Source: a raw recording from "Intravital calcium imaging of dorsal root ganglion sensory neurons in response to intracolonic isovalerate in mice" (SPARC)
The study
The authors image the exposed L6 dorsal root ganglion of live, isoflurane-anaesthetised mice (females and males, 10-30 weeks old) while isovalerate (200 μM) is given into the colon through a rectal catheter. A separate group receives alosetron, a 5-HT3 receptor antagonist, 10 minutes before isovalerate, to test whether serotonin signalling is involved.

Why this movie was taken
It is one of many recordings, collected to compare sensory neuron activity at baseline and after isovalerate, with and without alosetron, in both sexes. This mouse is in the alosetron plus isovalerate group. Grey is GCaMP6s in NaV1.8 neurons (brighter when calcium rises). Single-channel confocal, 433 frames from 0 to about 439 s (about 1 per second), 1.66 µm per pixel. Images are lightly smoothed, gamma 0.7, with one contrast for the whole movie, set separately for each movie, so brightness cannot be compared between movies. Movement is not corrected. The enema time and the protocol step covered are not recorded. The recording was not chosen for what it shows and may be uneventful.

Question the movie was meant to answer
Does calcium in individual ganglion neurons change during this recording, and if so in which cells, when and for how long?

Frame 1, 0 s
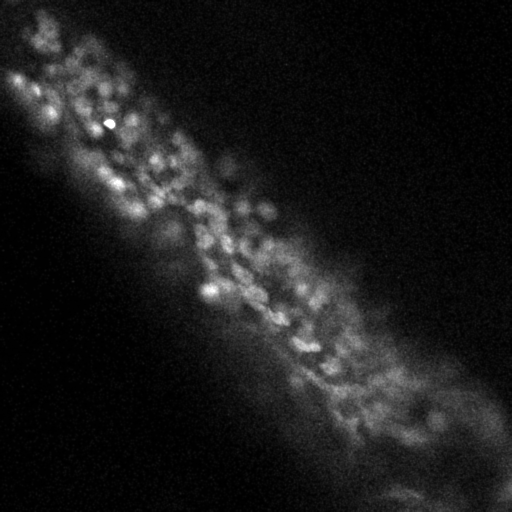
The L6 dorsal root ganglion houses the cell bodies of sensory neurons, whose axons run from the colon and other pelvic and hindlimb tissues to the spinal cord. GCaMP6s here marks NaV1.8 neurons, mostly small nociceptors. When spikes invade a soma, calcium enters through voltage-gated channels and the reporter brightens, then fades over seconds as calcium is cleared. Other work shows that isovalerate, a bacterial metabolite, excites gut enterochromaffin cells, which release serotonin onto 5-HT3 receptors on nearby afferent endings. Alosetron should block that step, so any response surviving it would point to another route or to ongoing activity. Only a minority of L6 neurons supply the colon, so few cells would be expected to respond.

Most labelled somata now share a moderate glow, consistent with resting calcium in neurons that differ in expression and depth. They are packed in a long band, with dim gaps probably occupied by unlabelled neurons, glia or vessels, and thin strands toward the narrower-celled end that are probably axons. One small, compact profile far outshines its neighbours: it may be firing, calcium-overloaded from injury, or simply a strong expressor or autofluorescent. A single frame cannot decide; a rise and decay would indicate activity.

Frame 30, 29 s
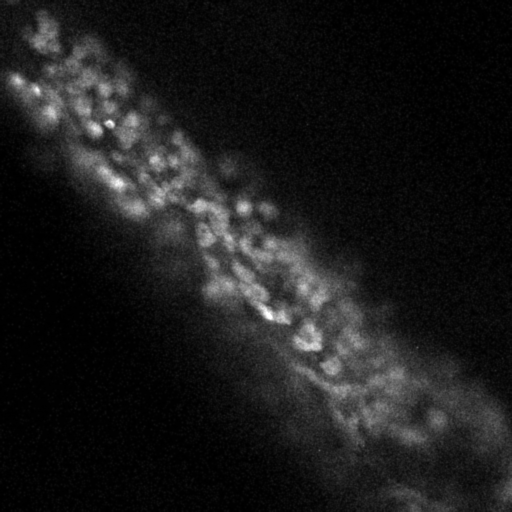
Individual neurons are changing their calcium separately, while most of the ganglion stays at its resting level. The bright soma on the ganglion's edge dims until about 14 s, rises again at 15-16 s and is near its neighbours' level by 27 s, so it probably clears one burst and then fires another. The compact profile does much the same: it dims from about 7 to 13 s, jumps back to full brightness within 2 s and fades from about 28 s. Fast rise and slow decay at a fixed site fit a neuron firing in bursts.

A narrow cell just beyond the waist and a soma past the axon strand flare at 7-13 s, then the strand's far tip at 17-21 s, each decaying over several seconds. A soma on the opposite margin brightens by 22 s, and at 28 s an elongated cell in the central chain and the soma capping the bright crescent-shaped pair follow. DRG somata have few direct synapses, so this scattered timing fits separate spike trains, probably ongoing firing; without the enema time, a response to isovalerate cannot be assigned.

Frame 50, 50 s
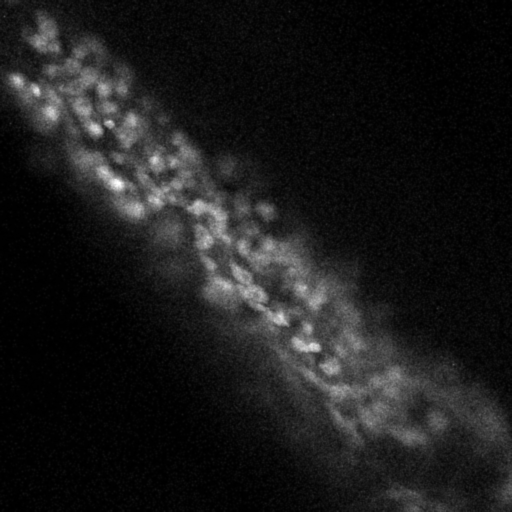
The three neurons that were bright at 29 s drop back toward their neighbours' level, so their calcium rises were short. The margin soma and the elongated cell in the central chain have largely faded by 33-35 s and stay low through 50 s, apart from a weak ripple in the margin soma near 43 s. Loss within a few seconds fits calcium being cleared once a brief spike burst ends. A focus shift alone explains this poorly, because the compact profile brightens again at 36 and 40 s while the chain cell does not.

The soma capping the crescent-shaped pair is also at rest by 33 s. A smaller profile tucked between it and the pair rises separately at 40-47 s, so these are probably two cells with their own spike trains. The pair itself stays bright, suggesting sustained calcium or strong expression. A second chain cell fires at 31-36 s, and a round profile beside the axon strand brightens at 32-37 s and decays, probably another neuron's transient.

Most somata hold their resting glow. Sparse, brief, unsynchronised events still look more like ongoing activity than a coordinated response, although the enema time is unknown.

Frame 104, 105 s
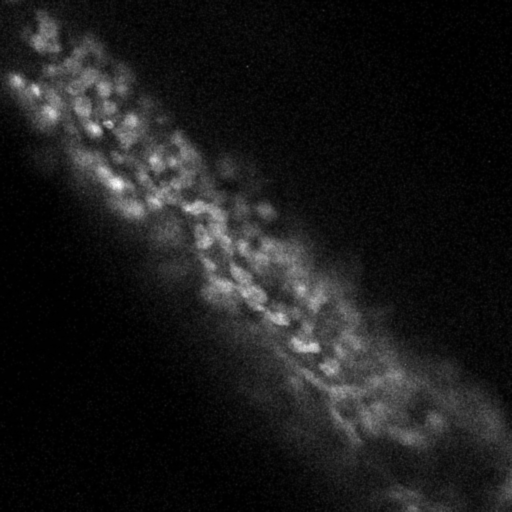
Individual neurons keep firing in brief, scattered episodes, now with stronger calcium rises than most seen earlier. A rounded soma in the waist flares to one of the highest levels in the ganglion at 53-58 s and again at 99-104 s, decaying in place each time, which fits two intense spike bursts in one neuron. At 66-68 s two widely separated cells flare: one beside the compact profile, and one at an end of the crescent-shaped pair. Both are near rest by 77 s. A margin soma and the axon strand's far tip follow at about 86 s and are near rest within about 10 s. At 96 s a narrow, elongated profile beside the waist rises briefly, while another soma at the waist stays raised from about 90 to 105 s. Neighbouring cells barely change, which argues against a focus shift. Most rises last under 10 s, and shared timing cannot establish coupling.

The pair's steady glow survives the flare, so strong expression now seems likelier than sustained calcium. The strand's tip has now fired twice with the same fast rise and slow decay, and a site along the strand also rises at 95-99 s.

This sparse firing persists in an alosetron-group mouse, but whether isovalerate has been given is unknown, so it shows neither a drug-resistant response nor a block.

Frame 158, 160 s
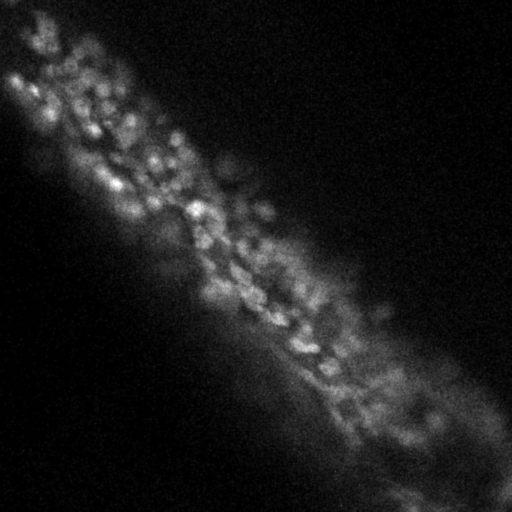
One neuron at the broad-cluster end of the waist now holds raised calcium much longer than earlier responders, while others keep producing brief, scattered rises. It climbs gradually from about 117 s, is clearly bright by 132 s and, with fluctuations, is at its highest at 160 s, suggesting repeated or prolonged firing rather than one short burst. Its neighbours stay near rest, although a slow focus drift could contribute.

A soma on the outer margin is bright at 123 s, dim at 132 s, bright at 141 s and dim again by 150 s. Its adjacent cell stays steady, so this fits two separate spike bursts. A narrow profile in the central chain flares at 122-128 s, at the site that fired at 28 s, and the soma capping the crescent-shaped pair fires at 112 and 133 s. A round profile beside the axon strand rises at 136-139 s, as the same profile did at about 52 s. One end of the crescent-shaped pair and a small soma beside it brighten at 149-150 s and subside by 160 s, when two further margin somata appear.

The same neurons fire again and again, but most remain at rest. With no coordinated onset visible, a response to isovalerate still cannot be assigned.

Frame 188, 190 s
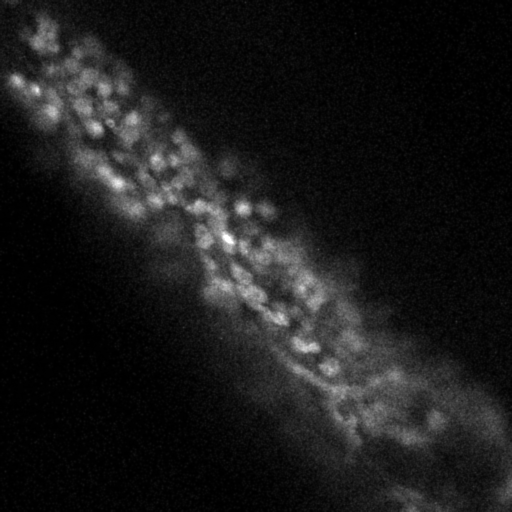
The waist soma's long episode ends, and firing then becomes clustered across much of the ganglion, with about 22 rises beginning between 164 and 178 s. The waist soma falls from its peak at 160 s to near rest by 162-163 s.

From 164 s the narrow profile beside the waist and a small soma on the far side of the central gap flare, followed by the small profile on the near side of the waist (167-173 s), the broad-cluster soma that fired at 68 s (171-178 s), the rounded waist soma (172-179 s) with the narrow profile beyond it (174-180 s), a central-chain soma and the axon strand's tip (both from about 176 s). Each stays lit in its own place for about 4-8 s, and the rises overlap, so separate spike bursts explain them and an object passing through a vessel does not. This crowding exceeds what independent timing of these cells would usually give, so a shared influence such as body movement, pelvic input or a stimulus is possible, but none is recorded.

The compact profile rises at 166-175 s and decays, real calcium activity rather than movement. The profile beside the waist fires again from about 183 s, and the outer-margin repeat responder rises from 182 s while its neighbour stays steady. Most somata still remain at rest.

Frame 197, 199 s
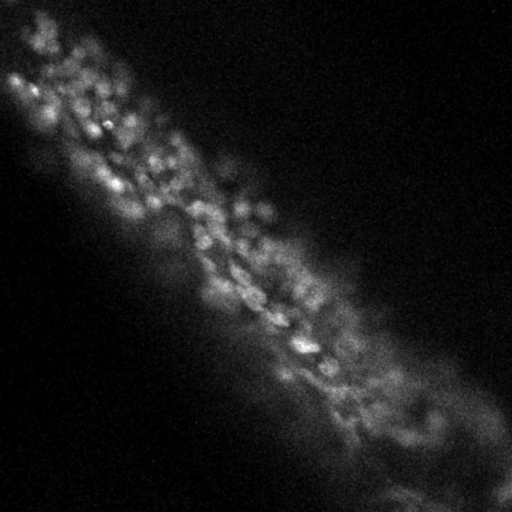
Calcium falls in one neuron as it rises in another, continuing the cell-by-cell pattern. The narrow profile beside the waist stays raised through 193 s, then fades within about 3 s to its neighbours' level by 196 s. Its episode, which began at about 183 s, therefore lasted around 12 s, probably repeated short spike trains followed by calcium clearance. The outer-margin soma also fades modestly by 199 s, while the cell beside it hardly changes.

The member of the crescent-shaped pair farther from the waist climbs from 196 s to a clear peak at 197-198 s and is still bright at 199 s. The same member rose at 150 s, whereas the flare at 68 s was in its partner, so each cell of the pair fires on its own on top of strong expression.

The round profile beside the axon strand appears from 198 s. It is the site that rose at about 52 and 137 s, and again it brightens within about a second while nearby somata hold steady, so a calcium rise is likelier than a focus shift. The compact profile rises again at about 196 and 199 s. No coordinated response is visible.

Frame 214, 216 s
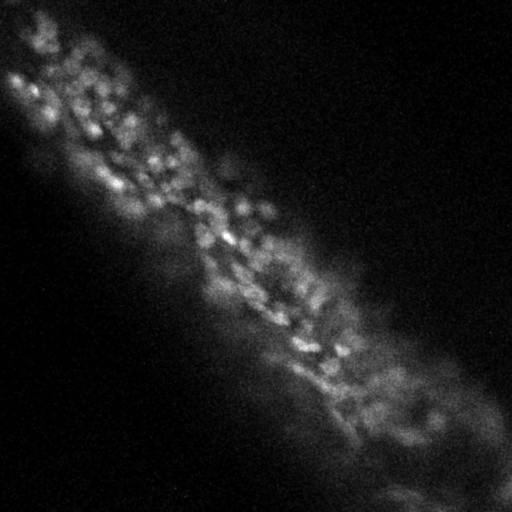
Separate neurons continue to fire in short episodes, and several become active almost together near the end. The crescent-shaped pair drops from its peak to its usual glow by 202 s and stays there, so its latest calcium rise lasted only about 5 s. The outer-margin soma peaks again at 207 s and subsides over the next few seconds while its adjacent cell barely changes, which strengthens the case for repeated spike bursts in that neuron.

At 213 s the narrow profile beside the waist, the one active at 183-193 s, rises sharply and is still bright at 216 s. A soma on the far side of the central gap brightens briefly at 213 s, a spot at the head of the axon strand jumps at 214 s and is already decaying by 216 s, and a small soma beside the crescent-shaped pair follows. A few cells are too few to indicate a shared stimulus.

The round profile beside the axon strand declines steadily from 199 s to rest by 204 s. This smooth decay, like those of somata firing elsewhere, fits calcium being cleared rather than a shift in focus. Most somata stay at rest.

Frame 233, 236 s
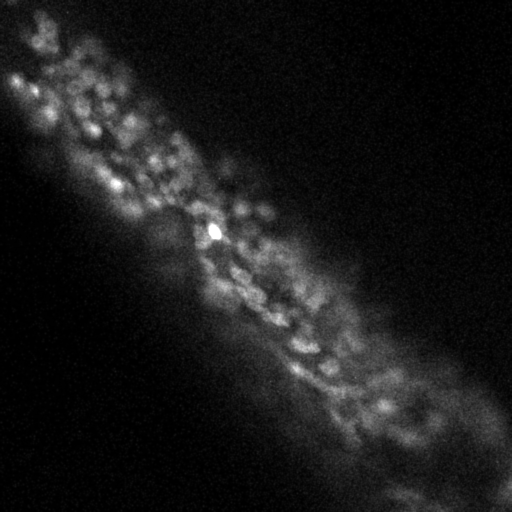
The rounded soma in the waist has just undergone another of the strongest calcium rises so far, while two earlier episodes have ended. It is little changed at 233 s and by far the brightest cell at 236 s, with close neighbours unchanged, which suggests an intense spike burst. This is the site that flared at about 53, 99 and 174 s, so one repeatedly active neuron is the best reading.

The narrow profile beside the waist peaks near 220 s and is back near rest within a few seconds, so its rise lasted up to about 10 s, during which the waist soma stayed quiet. The small soma beside the crescent-shaped pair stays raised from 214 to 226 s and fades by 230 s, a persistence that fits repeated spikes.

The spot at the head of the axon strand, which fired at 214 s, had decayed by about 224 s and brightens again from 235 s, and a soma beyond the strand rises from 233 s. Both climb over more than one sample while cells next to them hold steady, so calcium rises are likelier than movement. The outer-margin soma and the soma capping the pair also fire briefly at 230-233 s. Most somata remain at rest, with no ganglion-wide response.

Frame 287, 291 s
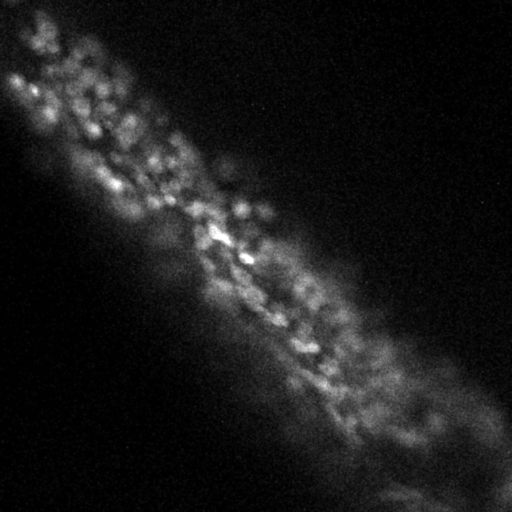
Separate neurons keep firing briefly, until a cluster of rises begins in the waist and the narrower-celled end from about 287 s. The waist soma's intense rise at 236 s is gone by 245 s, as expected for a short spike burst followed by calcium clearance. The strand's far tip fires again at 241-246 s, the broad-cluster soma that flared at 68 and 172 s does so at 253-258 s, and a spot at the near end of the crescent-shaped pair rises at 281 s.

The spot at the head of the axon strand rises strongly at 262 s and decays over about 8 s, at the site active at 214 and 235 s, so repeated firing is likelier than a change of focus.

Between 287 and 291 s the far member of the pair, the outer-margin soma and several cells around the waist and strand brighten within seconds of one another. At 291 s the rounded waist soma, the elongated profile touching it and the narrow profile just beyond flare together, as the soma and the narrow profile did at 174-176 s. The soma has also fired alone at 236 s and the elongated profile alone at 164, 189 and 220 s, so these are separate neurons whose joint firing may reflect shared input or chance. The broad cluster stays at rest.

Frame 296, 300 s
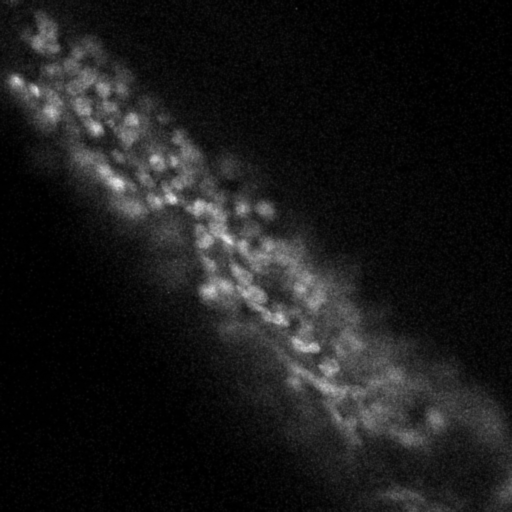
The cluster of firing widens to neurons along the waist, central chain and axon strand before calcium clears. The rounded waist soma and the elongated profile touching it peak near 293 s, dim in place through 295 s and approach rest by about 300 s. This gradual decay fits GCaMP6s reporting spike bursts. The narrow profile beyond is already fading at 293 s, so the flares overlapped but followed separate time courses.

The small profile on the near side of the waist rises from 291 s, peaks at 295 s and is still raised at 300 s. A narrow profile in the central chain fires from 292 s and its neighbour at 295 s. The head of the axon strand and the round profile closest to it also rise from 290-291 s, whereas the second round profile beside them, active earlier, stays at rest, which argues against a focus shift.

The edge soma on the inner margin, bright at the start of the movie, fires again at 297-299 s. On the outer margin, the repeat responder dims while its previously steady neighbour brightens slightly. Over this half of the ganglion the background glow between bright cells also rises modestly, probably from active cells out of focus, while the broad cluster does not change.

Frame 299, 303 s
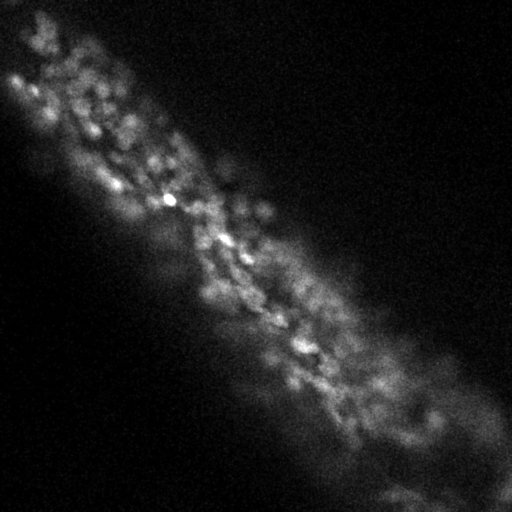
A second wave of calcium rises starts within about 2 s in roughly ten neurons at the waist and in the narrower-celled half of the ganglion. The small profile on the near side of the waist, still raised from its last burst, is very bright at 302 s and stays bright at 303 s, so it fires repeatedly. At 303 s the elongated waist profile and the narrow one beyond it flare together again, as at about 291 s. An end of the crescent-shaped pair and sites on and beside the axon strand brighten at the same moment.

Together with the wave that began near 287 s, this is more crowding than separate timing of these cells would usually produce. Shared afferent input, a body movement or a stimulus reaching one territory, or electrical coupling, which other work reports between some DRG neurons, especially after injury or inflammation, could all contribute. The second round profile beside the strand hardly changes and the tissue does not jump, so a focus shift is an unlikely cause. The broad cell cluster remains at rest, so the wave is regional rather than ganglion-wide, and without the enema time it cannot be tied to isovalerate.

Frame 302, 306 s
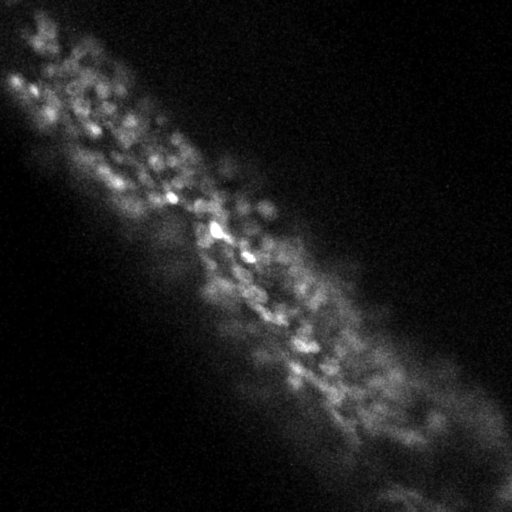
The rounded waist soma joins the regional cluster with another intense calcium rise, its second in about 13 s. It is inconspicuous at 303 s, saturating-bright at 304 s and still bright at 306 s, while the elongated profile touching it persists as a dimmer tail. That tail flared a second earlier. It also fired without the soma at 96, 164, 189 and 220 s, and the soma fired without it at 236 s, so the tail is a separate neighbouring neuron rather than the soma's process. Sampling each second cannot reveal spike direction or coupling.

The narrow profile beyond and the small near-side profile also stay raised, the latter dimming slightly. Several sites glowing in place for about three seconds fit overlapping activity in neighbouring neurons.

A small soma at the head of the axon strand is bright from 303-304 s, as at 291 s, and a narrow central-chain profile fires again from 305 s, about 12 s after its last burst. The round profile nearest the strand's head is still raised. The background glow of this half of the ganglion peaks near 304 s and begins to fall, while the broad cluster stays at rest, so activity remains regional.

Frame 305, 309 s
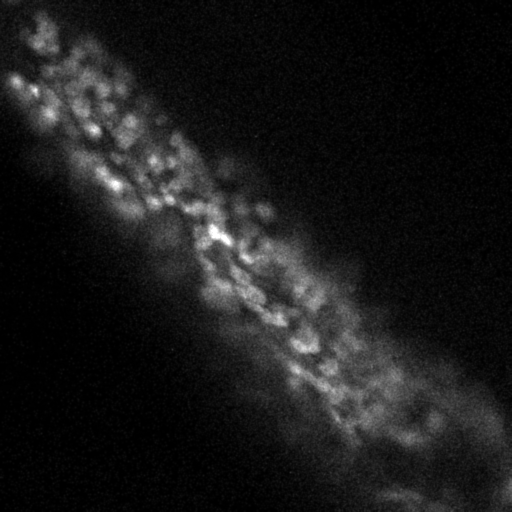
The local cluster at the waist is switching off as its neurons clear calcium, each on its own schedule. The small near-side profile is already fading at 307 s and is much dimmer by 309 s, ending a rise of about 7 s. The narrow profile beyond the waist also dims stepwise, leaving a weak remnant. These gradual declines in place fit spike bursts ending, followed by calcium buffering and extrusion plus slow GCaMP6s decay.

The rounded waist soma stays intense through 307 s, then clearly dims. Its elongated neighbour instead brightens at 308 s and remains strong at 309 s, when a faint notch separates the two. Opposite time courses are further evidence that these are two neurons with their own spike trains.

The small soma at the head of the axon strand and the round profile beside it fade gradually, which suggests that these too are clearing calcium. The soma capping the crescent-shaped pair rises weakly at 308-309 s. The background glow of this half of the ganglion keeps falling, and the broad cell cluster has taken no visible part.

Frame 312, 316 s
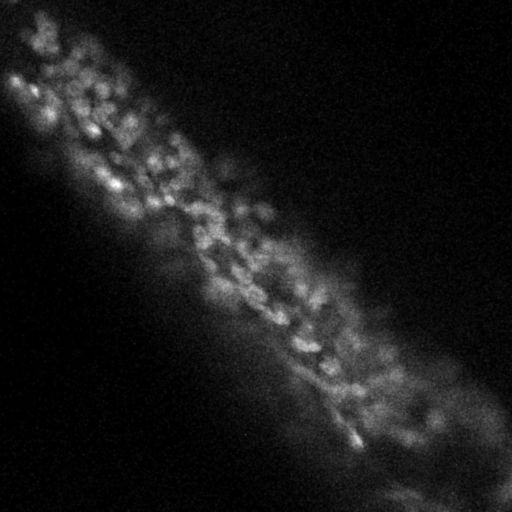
The waist cluster finishes clearing its calcium, and firing returns to single, scattered neurons. The rounded waist soma and the elongated profile touching it fade together through 310 and 311 s and sit near their neighbours' level by 313 s. This smooth decline in place fits spike bursts ending, and puts the soma's episode at roughly 9 s.

The small profile on the near side of the waist flares again at 311 s, then fades by about 316 s. With its rises at 291-295 and 302 s, this suggests a neuron producing repeated short bursts about 7-9 s apart, superimposed on calcium that has not fully cleared, although so few events cannot establish a rhythm. The outer-margin soma also fires at 311-312 s.

A small soma beside the axon strand brightens from 313-314 s and stays raised at 316 s, probably firing. The strand's far tip jumps in brightness at 316 s. It did the same at about 17, 86, 177 and 241 s, each time with a fast rise and a decay over several seconds, so repeated calcium entry is far likelier than a shift in focus. Most neurons remain at rest.

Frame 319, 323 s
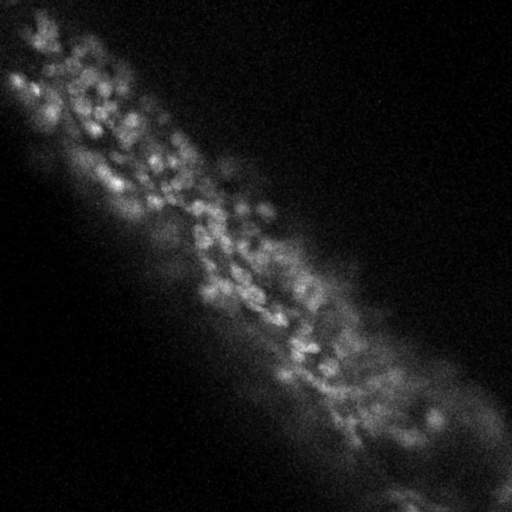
One neuron in the broad cell cluster fires a short, strong burst while activity near the axon strand subsides and then returns at other sites. Its soma rises abruptly between 316 and 317 s, stays intense through 319 s, fades by 321 s and is near its neighbours' level by 323 s. Fast calcium entry followed by slower clearance in one place, with the adjacent bright soma steady, fits a spike burst. The same soma fired at about 67, 172 and 253 s, so it bursts repeatedly with more than a minute between events.

The strand's far tip stays bright at 317 s, then dims stepwise through 321 s, a decay that confirms a calcium rise in either an axon segment or a small soma at its end. The small soma beside the strand also returns to rest by about 319 s.

At 322 s the round profile beside the strand rises within about a second, and a small soma adjoining the crescent-shaped pair follows at 323 s. Their onsets differ by a second and other nearby cells do not change, so two short spike bursts are likelier than a focus shift. The round profile rose in the same way at about 52, 137, 198 and 266 s. Most neurons remain at rest.

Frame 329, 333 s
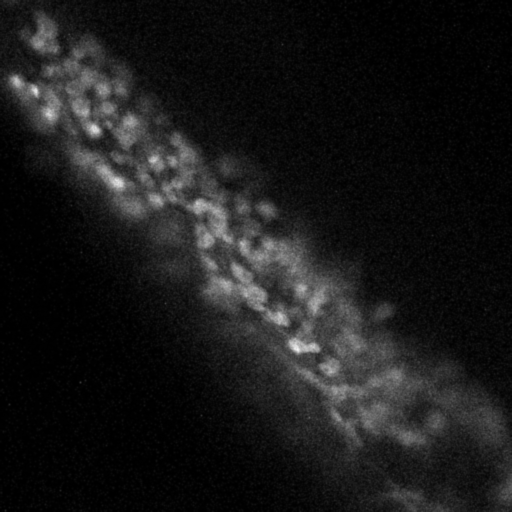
One neuron of the crescent-shaped pair fires another strong burst while its partner stays near its usual glow. The end nearer the central chain is ordinary at 326 s and the brightest cell in the ganglion at 328 s. It stays intense at 330 s, begins to dim at 331 s and is still slightly raised at 333 s. Fast calcium entry followed by slower clearance in a fixed place fits a spike train lasting roughly 7 s. This is only the second strong burst of this member, after the one at 66-75 s. The other member has risen more often and more weakly, so the two are separately active cells.

The round profile beside the axon strand fades over about 6 s, reaching rest by 329-330 s, and the small soma adjoining the pair dims more unevenly, as expected when calcium is cleared after short bursts. The soma beyond the strand rises weakly at 325 s and is at rest by about 330 s.

On the margin opposite the strand, a faint soma steps up only at 333 s, at a site that also flickered at about 93 and 159 s, so brief firing is plausible. Other neurons remain near rest, so activity is confined to single cells.

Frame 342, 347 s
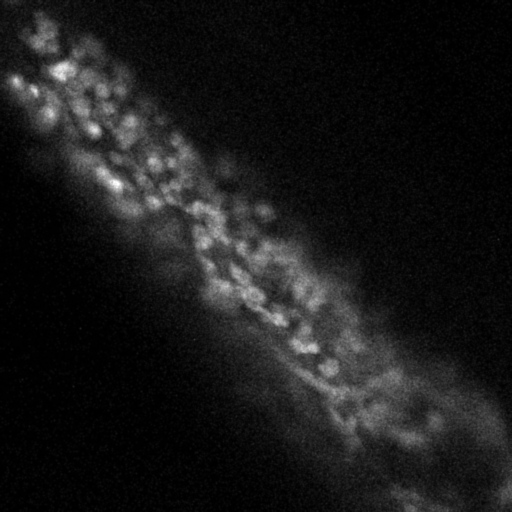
The ganglion becomes nearly quiet for about 10 s before one neuron fires strongly. The active member of the crescent-shaped pair finishes clearing its calcium and is back at its usual glow by about 337 s. The faint soma on the margin opposite the strand dims smoothly from 333 s to rest by 338 s while its neighbours hold steady, so a brief, small calcium rise is likely there.

From 337 to 345 s the rises are few and weak: a cell in the central chain brightens modestly at 341 s and decays over the next 5 s, and the resting glow is preserved. Because many of these neurons fire only every half-minute or more, such a pause can arise by chance and need not mean suppression.

At 347 s a soma in the far part of the broad cell cluster, away from the axon strand, abruptly becomes the brightest cell while those around it barely change. This fits rapid calcium entry during a spike burst, perhaps including an adjoining cell because the bright profile is broad; its decay is still needed. The lull followed by a single flare again suggests sparse firing rather than a sustained response.

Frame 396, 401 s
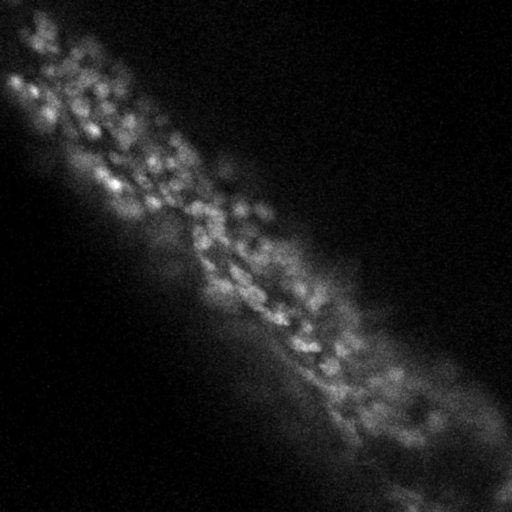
Single neurons keep firing briefly, with no build-up across the ganglion. The soma that flared at 347 s in the broad cell cluster stays bright to about 352 s and is near its neighbours' level by 356 s, as expected when a spike burst ends and calcium is cleared. The soma capping the crescent-shaped pair fires at 348-352 s and an elongated central-chain cell at 353-357 s. The outer-margin repeat responder fires from 351 s and again from 394 s, while its adjacent cell changes little.

The rounded waist soma flares from 369 s, stays intense to about 373 s and is near rest by 383 s, again at the site of the earlier intense rises. A narrow profile touching it brightens at 386-392 s without the soma, as it has before, so the two need not fire together.

A small soma beside the crescent-shaped pair fluctuates from about 379 s, peaks at 392 s and remains weakly raised at 401 s. The round profile beside the axon strand rises again at 391-392 s and decays, its sixth such event about a minute apart, and the soma adjoining the pair fires at 389 s. Such recurrence in place marks them as active neurons. The compact profile has a small rise at 364-366 s.

